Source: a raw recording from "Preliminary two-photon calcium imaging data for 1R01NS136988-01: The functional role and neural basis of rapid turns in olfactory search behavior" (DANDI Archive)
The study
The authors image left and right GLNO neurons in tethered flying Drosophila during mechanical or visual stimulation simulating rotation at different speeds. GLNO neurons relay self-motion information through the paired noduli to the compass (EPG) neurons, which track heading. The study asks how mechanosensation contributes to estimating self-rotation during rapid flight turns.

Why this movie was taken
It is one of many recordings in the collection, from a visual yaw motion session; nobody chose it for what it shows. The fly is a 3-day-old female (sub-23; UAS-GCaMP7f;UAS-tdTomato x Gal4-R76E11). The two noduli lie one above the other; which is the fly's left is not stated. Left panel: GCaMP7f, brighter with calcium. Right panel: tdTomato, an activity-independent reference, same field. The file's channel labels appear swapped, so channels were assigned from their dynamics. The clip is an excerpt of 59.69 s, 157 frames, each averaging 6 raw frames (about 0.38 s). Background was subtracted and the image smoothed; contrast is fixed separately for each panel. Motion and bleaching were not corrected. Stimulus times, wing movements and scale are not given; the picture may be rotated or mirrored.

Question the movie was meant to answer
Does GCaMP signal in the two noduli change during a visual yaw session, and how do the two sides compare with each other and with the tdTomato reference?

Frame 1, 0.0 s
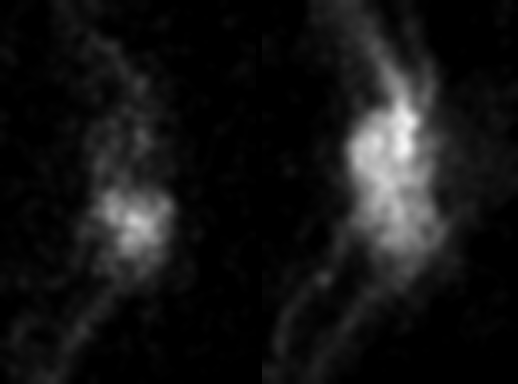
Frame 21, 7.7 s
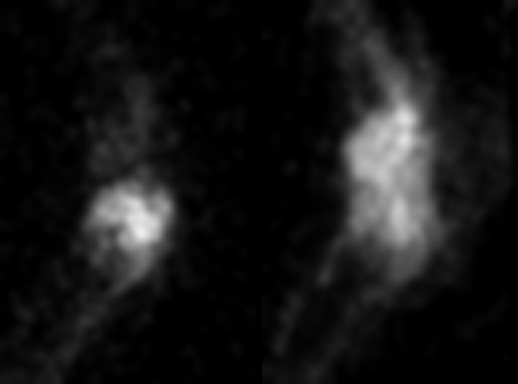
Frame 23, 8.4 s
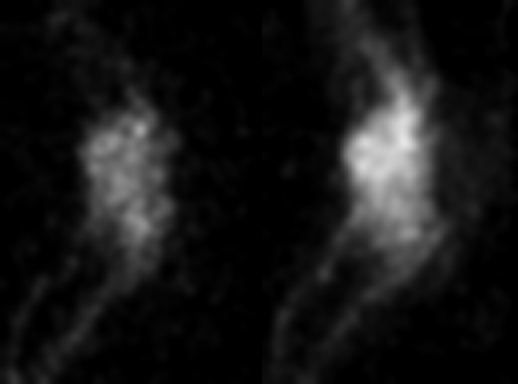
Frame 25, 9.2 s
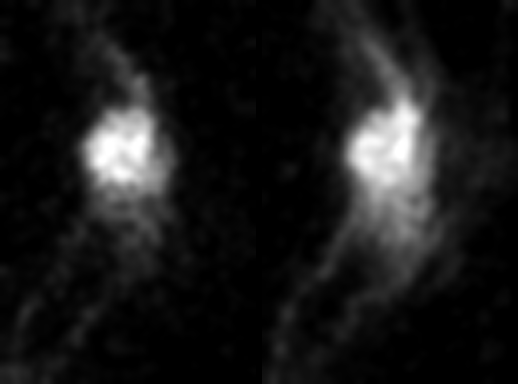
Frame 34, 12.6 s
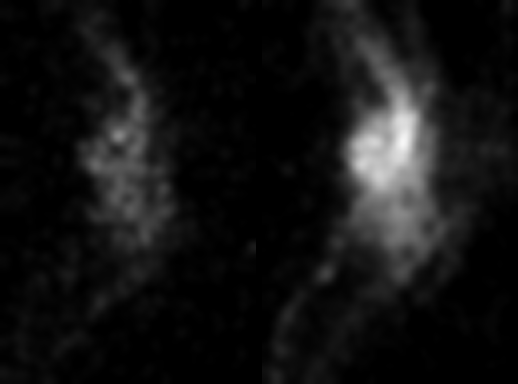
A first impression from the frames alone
Side-switching changes regime near 30 s, about where agreement with the fly's second session ends. Seen in frames: before about 30 s, bouts mostly last several seconds (upper 18.0-23.0 s, lower 24.1-29.1 s). After 30 s they are often one or two seconds long and irregular (upper 30.6-31.8, lower 32.5-33.3, upper 42.9-43.2 s), although a long lower bout returns at 43.6-48 s. The summary reports that a second session of this fly shows nearly the same switching from about 14 to 30 s of this clip and then diverges. Inference: the GLNO pair may follow a shared yaw schedule early, then be driven mainly by self-generated turning, closed-loop feedback or a randomised stimulus. If so, one clip would contain both externally and internally driven GLNO activity in the same cells.

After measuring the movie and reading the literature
Fly turn neurons drift off a shared rhythm
In five recordings from four flying fruit flies shown moving scenery, left and right turn-signalling neurons alternate on one shared rhythm of about 12.6 seconds, and this recording follows that rhythm on and off, both before and after 30 seconds, rather than switching once into a new mode.

GLNO neurons carry turning signals into the noduli, and in this fly the two noduli take turns being bright (r = -0.73). The first reader saw long bouts before 30 s, short irregular ones afterwards, and loss of agreement with the fly's second session at about that moment, and inferred a change from stimulus-driven to internally driven activity. The decisive tests, against stimulus and wingstroke records or in darkness, cannot be run here.

The switches are real and opposite on the two sides, with stable focus and total red signal. GCaMP leaks into the red channel, and sub-pixel registration shifts follow it; neither could make the switching. Averaging six raw frames (0.38 s) cannot create a 12.6 s rhythm, but hides fast events, and the one-minute excerpt leaves a dozen bouts. Bouts average 6.0 s early and 4.3 s late, yet the longest (12.2 s) is late and no change-point test is significant (p = 0.63 free, 0.145 fixed).

Aligned by raw frame number, 5 of 5 visual movies from 4 flies share one cycle of about 12.6 s, in phase within 0.4 s; the single mechanosensory movie does not lock (held-out r 0.70-0.87 in the other four visual movies, 0.55 in main, 0.17 mechanosensory). Three flies without this one suffice (p = 0.002). A shared timed drive is therefore shown; that it is a yaw reversal is inferred.

Against this schedule the main movie has no single break. It misses the upper phase due at 4.6 s, follows well at 14-30 s (r = 0.93), partly at 30-36 s, well at 36-42 s (0.92), not at 42-50 s (-0.10), and again at 50-60 s (0.73). Its worst 8-s misfit begins at 5 s. Agreement with session 160 up to 30 s is mainly both movies following one schedule, though residuals also agree there (r = 0.63); the comparison could not reveal the early miss because session 160's clip starts at 14.2 s. At 42-50 s session 160 stays on schedule (0.71).

How unusual is the lapse? Only main loses a whole cycle (one-cycle r < 0.3 in 1 of 5 visual movies). Over 8 s it is not unique: 163 reaches -0.17 against -0.22 here, and 167 has similar misfit. It is one event, chosen after looking. Some short bouts may be stimulus-locked, since a mid-half-cycle wobble recurs across flies.

So mixed drive survives only as a possibility. Self-generated turning, reduced gain, a different stimulus stretch or ordinary variability all fit. The record reports none of this. The nearest result opened is turn-related P-EN asymmetry in the noduli of walking flies; the connectome paper suggested mixed sensory and motor input.

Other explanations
1. Self-generated turning (efference or mechanosensory) overrides the visual drive in lapses. For: 160 holds the schedule while 159 does not; the signal stays one-sided at 43-48 s. Against: no wing record, single event. About 0.3.
2. Lapse in flight, arousal or visual gain. For: more low-contrast time late (40% against 18%). Against: strong lower bout at 43.6-48 s. About 0.3.
3. The stimulus differed in session 159 (order, speed or a closed-loop stretch). For: no log. Against: same phase before and after the lapse, and one schedule in all four other visual movies. About 0.2.
4. Short bouts are partly stimulus-locked. For: template third harmonic 0.61 against 0.92 for the fundamental, with mid-half-cycle excursions in several flies; adding it raised held-out r in 4 of 4 movies (0.49-0.74 to 0.70-0.87). Against: it does not explain 42-50 s. About 0.6 as a contributor.
5. Ordinary trial-to-trial variability, of the kind also seen briefly in 163 and 167, plus chance ordering of a dozen bouts, makes the apparent 30 s step. Consistent with p = 0.145 and 0.63. About 0.6 for the step itself.
6. Imaging artefact (drift, focus, bleed-through). Sub-pixel shifts track the signal through red leakage, but opposite changes on two sides, stable red total and focus argue against it. About 0.03.

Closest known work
Nearest opened: PMC5440168 (passages). The two noduli of walking flies show P-EN calcium whose right-left difference correlates with turning velocity in darkness (N = 10 flies). Same: paired noduli, antisymmetric turn signal. Differs: P-EN rather than GLNO, walking in darkness, no imposed visual rhythm. Left as new: GLNO terminals in flight locked to a shared timed schedule, and a one-movie loss of it.
PMC10175609 (opened in passages): locust columnar neurons innervating the noduli are tuned to direction of simulated yaw; names GLNO as the fly's equivalent of locust TN neurons. Differs: species, cell type, single-cell recording.
PMC9477501 (opened in passages): connectome; GLNO (4 cells) input to PEN; suggests LNO cells could combine sensory and motor self-motion signals, needing physiology. Differs: anatomy only.
PMC6283239 (not opened; listing only): catalogue of nodulus cell types.
PMC10354172 (not opened; listing only): motion vision pathways in a bee brain.

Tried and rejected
A 30 s change point by permutation on bout length: not significant (p = 0.63 free, 0.145 fixed). A 30 s step in misfit to the template: best split 37 s, 12% of circular shifts as large; largest 8-s misfit starts at 5.0 s. The claim that main's lapse is deeper than in every other visual movie: withdrawn for 8-s windows (163 and 167 come close), kept only for a full cycle. Clock slippage between sessions 159 and 160: +/-3 s of lag did not rescue 40-58 s. Shift, focus, bleaching and saturation: small shifts and total red share some 12.6 s power because GCaMP leaks into red; they cannot make side-switching. A fundamental-only template predicted 168 poorly when held out (r 0.49) and needed the third harmonic (0.87), so part of the template form is chosen after the fact. Main is only marginally specific in phase over the whole clip (5.6% of phases as good). Mechanosensory movie: no overall lock, though one 12 s window reached 0.80 by chance, so single windows are weak evidence. Unrestricted pairwise lag searches give high maxima because the signals are periodic, and were not used.

